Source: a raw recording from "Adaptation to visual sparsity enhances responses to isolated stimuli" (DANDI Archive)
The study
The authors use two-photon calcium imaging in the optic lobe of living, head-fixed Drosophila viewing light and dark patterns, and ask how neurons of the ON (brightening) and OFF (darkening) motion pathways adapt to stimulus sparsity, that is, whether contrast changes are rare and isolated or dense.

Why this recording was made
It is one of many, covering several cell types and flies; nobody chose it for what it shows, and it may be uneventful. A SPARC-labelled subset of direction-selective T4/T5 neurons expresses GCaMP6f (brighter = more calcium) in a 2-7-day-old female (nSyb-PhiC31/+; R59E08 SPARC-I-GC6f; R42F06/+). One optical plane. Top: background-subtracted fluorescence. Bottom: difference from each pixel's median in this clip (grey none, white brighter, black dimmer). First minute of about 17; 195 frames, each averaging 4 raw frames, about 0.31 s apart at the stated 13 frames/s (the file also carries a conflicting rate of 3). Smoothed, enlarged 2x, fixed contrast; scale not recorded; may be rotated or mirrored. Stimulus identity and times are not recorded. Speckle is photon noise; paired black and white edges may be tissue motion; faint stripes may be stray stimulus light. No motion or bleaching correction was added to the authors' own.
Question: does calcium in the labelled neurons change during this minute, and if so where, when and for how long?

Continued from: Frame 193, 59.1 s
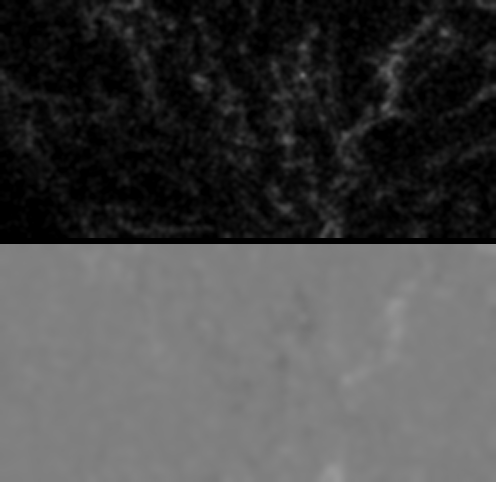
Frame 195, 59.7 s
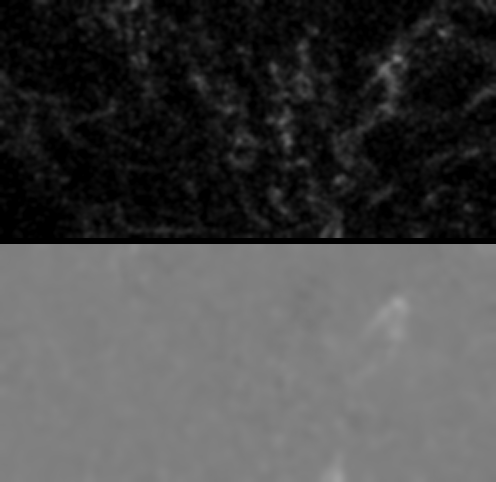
The labelled T4/T5 arbors stay close to rest, with at most a weak, local calcium rise on the branch beside the central strands. At 59.1 s a faint excess runs along much of that branch. By 59.4 s it is concentrated at the upper bend, and by 59.7 s it forms a hook with a slanting side process while the lower branch returns toward its median. Mild depolarization of one cell with a process there could do this.

However, the excess changes shape more than strength, and other dim outlines change in the same steps, including a ring-like group in the central mesh. A depth shift bringing different neurites into the plane is therefore at least as likely. The central strands' slight deficit also eases by 59.7 s, as expected if tissue moved back.

The paired processes at the field edge stay modestly raised, now about two seconds after they appeared, which suits sustained mild calcium or a lasting shift better than one GCaMP6f transient.

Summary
T4 and T5 neurons compare brightening (T4) or darkening (T5) at neighbouring points in visual space. From other work, T4 dendrites lie in medulla layer 10 and T5 dendrites in lobula layer 1 (PMC6338461), and four subtypes of each prefer the four cardinal directions (PMC5582866); preferred motion depolarizes them, calcium channels open, and GCaMP6f reports the calcium. Here the sparsely labelled arbors were mostly near rest, interrupted by four short clusters of activity about 10-12 s apart. One beaded strand was active as the clip opened and recovered by 0.9 s. Between 11.4 and 13.2 s, calcium rose in a swelling, a chain, a second strand and a third strand in turn; the third kept a tail, with a small second rise near 16 s, until about 18-19 s. From 23.7 to 25.5 s activity passed through a compact group, a contorted strand, a middle strand, the third strand and then the second strand again, and declined by 27.7 s. At 33.5 s the third strand surged first, followed at 34.5-35.1 s by arbors on the opposite side; most recovered by 37.2 s. A weaker cluster at 45.8-47.7 s also ended on that side. The last eight seconds brought only slow, modest changes that depth shifts could explain. Fast, joint rises suggest whole arbors depolarizing, with pumps and buffers restoring calcium afterwards.

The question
Yes, calcium changes, and the movie answers where, when and for how long fairly clearly for the large events, but only partly for the weak ones. Strong rises in beaded strands and some connecting neurites appear at 11.7-13.5, 23.7-26, 33.5-35.4 and 45.8-47.7 s, with a smaller one already under way at 0 s. Onsets took about 0.3-0.6 s; most recoveries took 0.6-3 s, and the longest tail lasted about five seconds. Many strands rise several-fold with no comparable dimming beside them, so movement is a poor explanation. The slow changes on the side branch, including 59.7 s, remain ambiguous. The spacing and ordered spread suggest a stimulus; two other T4/T5 flies, imaged with the same frame count, also respond strongly within a few seconds of some of these times, but they have other events too, so this is only a hint. Without stimulus records, the movie cannot show what drove the events or whether cells adapted to sparsity.

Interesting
1. The third strand, judged by its beads and spur, is active at 0.0, 13.2, 24.9 and 33.5 s, and the second at 12.6 and 25.5 s. The third strand's response is smaller at 24.9 s, and its tail is long after 13.2 s but short after 33.5 s. One cell may be driven repeatedly with different strength and duration. I am fairly sure of the recurrence, unsure of the cause. Tracing both strands through all 17 minutes against stimulus records would separate visual drive from spontaneous activity.

2. The order of activation reverses. Near 12 and 24 s activity runs mainly toward the third strand; at 33.5-35.1 s it starts there and runs the other way, through largely different arbors, and the cluster near 46 s roughly follows that second course. This would fit patterns moving in opposite directions across a retinotopic map, each driving cells that prefer it. Confidence is moderate for the reversal and low for the cause: there are only four clusters, and the second and third strands swap order near 25 s. The third strand also fires in both kinds of cluster, which a single strictly direction-selective cell should not do strongly unless the motion had another component. Mapping each strand's receptive field and preferred direction would test it.

3. At 34.8 s the beads gain far more than the long smooth neurite, which loses its excess sooner. Varicosities may hold more calcium channels, or thin processes may clear calcium faster. Confidence is moderate, since focus and thickness affect brightness. Fast volumetric imaging with a structural marker and a voltage indicator could distinguish these.

